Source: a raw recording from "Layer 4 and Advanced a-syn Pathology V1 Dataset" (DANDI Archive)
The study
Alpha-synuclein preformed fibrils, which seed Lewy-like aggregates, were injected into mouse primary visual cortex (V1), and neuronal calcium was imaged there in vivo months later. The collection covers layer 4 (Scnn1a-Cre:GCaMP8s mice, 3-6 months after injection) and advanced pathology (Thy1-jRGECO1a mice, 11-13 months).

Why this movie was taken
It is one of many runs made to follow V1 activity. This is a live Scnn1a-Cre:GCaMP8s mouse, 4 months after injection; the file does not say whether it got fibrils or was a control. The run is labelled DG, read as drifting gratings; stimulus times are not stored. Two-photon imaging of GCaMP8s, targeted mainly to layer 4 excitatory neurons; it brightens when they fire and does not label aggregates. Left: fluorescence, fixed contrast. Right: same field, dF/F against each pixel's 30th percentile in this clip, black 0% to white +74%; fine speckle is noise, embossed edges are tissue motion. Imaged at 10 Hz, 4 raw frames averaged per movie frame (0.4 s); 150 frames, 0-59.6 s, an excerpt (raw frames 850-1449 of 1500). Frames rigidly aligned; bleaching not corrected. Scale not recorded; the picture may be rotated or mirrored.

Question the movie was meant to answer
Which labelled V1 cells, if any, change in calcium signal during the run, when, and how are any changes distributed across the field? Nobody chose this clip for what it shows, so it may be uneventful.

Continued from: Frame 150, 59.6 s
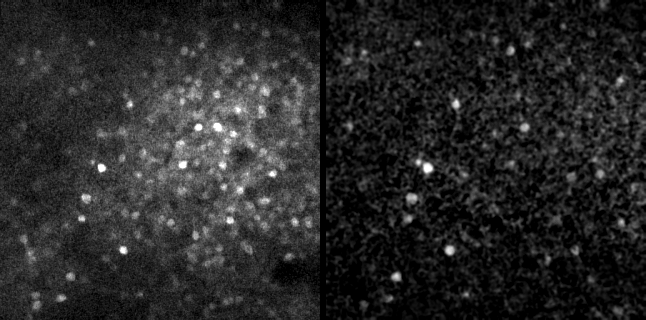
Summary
Layer 4 excitatory neurons receive V1's main thalamic input, excite one another and pass activity on; spikes admit calcium, which GCaMP8s reports. For most of the minute a small, changing set of cells is active. One strong cluster soma at 0.0 s soon fades, then bursts pass between scattered cells until a near-silent moment around 10 s. From 16.0 to 24.0 s neighbouring lower-margin cells lead, with staggered, repeated signals. Activity then moves to the cluster's upper side and outlying cells (28-40 s), and three widely separated cells are active together around 45.2-46.0 s. The cluster soma from the start is intermittently raised again from 35.6 s and strong from about 48.8 to 58.4 s. At 51.2 s the field-wide signal reaches its highest level and the number of raised cells roughly doubles, staying high to the end as flank cells come to dominate. Field-wide diffuse rises alternate with lulls about every 4 s. They are probably shared synaptic drive in neuropil: somata mostly brighten in step with their surroundings, so focus movement is at most a small part. Somatic bursts persist through several lulls, so firing is partly independent of that signal.

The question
The movie answers this largely. Individual labelled cells clearly change: the lower-margin cells at 20.0 s, separated cells at 46.0 s and flank cells at 59.6 s, against the quiet field at 10.0 s. Active cells are sparse and spread across the field, at most a few tens at once, with temporary local groupings along the lower margin and flank, and the dense cluster never bursts as a whole. The field-wide signal and the onsets of cell bursts both recur most strongly at 4.0 s, as a repeating grating sequence would produce. Other grating runs give partial support: the field-wide signal has a 4.0 s component in runs from two other mice, clear in one and weaker in the other, and burst onsets favour 4.0 s in one of them. A second grating run from this mouse shows little of it, and no 4.0 s peak stands out in two spontaneous runs. Visual drive is therefore likely but not proven. Orientation preference and any effect of alpha-synuclein cannot be judged without stimulus times and treatment.

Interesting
1. Diffuse rises recur every 4.0 s or so through the minute, by up to about a quarter of the signal from trough to peak, and three somata near the lower margin and flank repeatedly rise in step (for example near 8.0, 23.6, 28, 35.6 and 39.6 s). The likeliest cause is a 4 s stimulus cycle; in other work V1 neuropil responds to gratings more reliably than nearby somata and its stimulus-independent fluctuations are coherent over long distances (PMC5519560). I am confident of the recurrence and fairly confident that it is visual; arousal or a brightness change common to the whole field could add to it. Test: align with stimulus, pupil and running records, and image a calcium-independent fluorophore alongside.

2. One cluster soma, raised at 0.0 s, later signalled strongly for nearly 10 s across more than one 4 s cycle while its neighbour faded. It may have a strong preference, spike persistently, or be abnormally excitable or slow to clear calcium. Prolonged signalling is fairly certain; the mechanism is not. Test: measure its tuning and grey-screen activity, record its spikes, and compare such cells between fibril and control mice with aggregates stained afterwards.

3. Neighbouring margin cells took turns at 16-24 s, and many cells across the field became active from 51.2 s to the end. Recurrent links or shared input could group the margin cells, and a change of arousal or stimulus could produce the late recruitment. Slow drift alone is unlikely for the latter because large gains far outnumber losses, but the cause is unknown. Test: compute correlations across runs against shuffled timing, compare with running and pupil size, then photostimulate single cells.

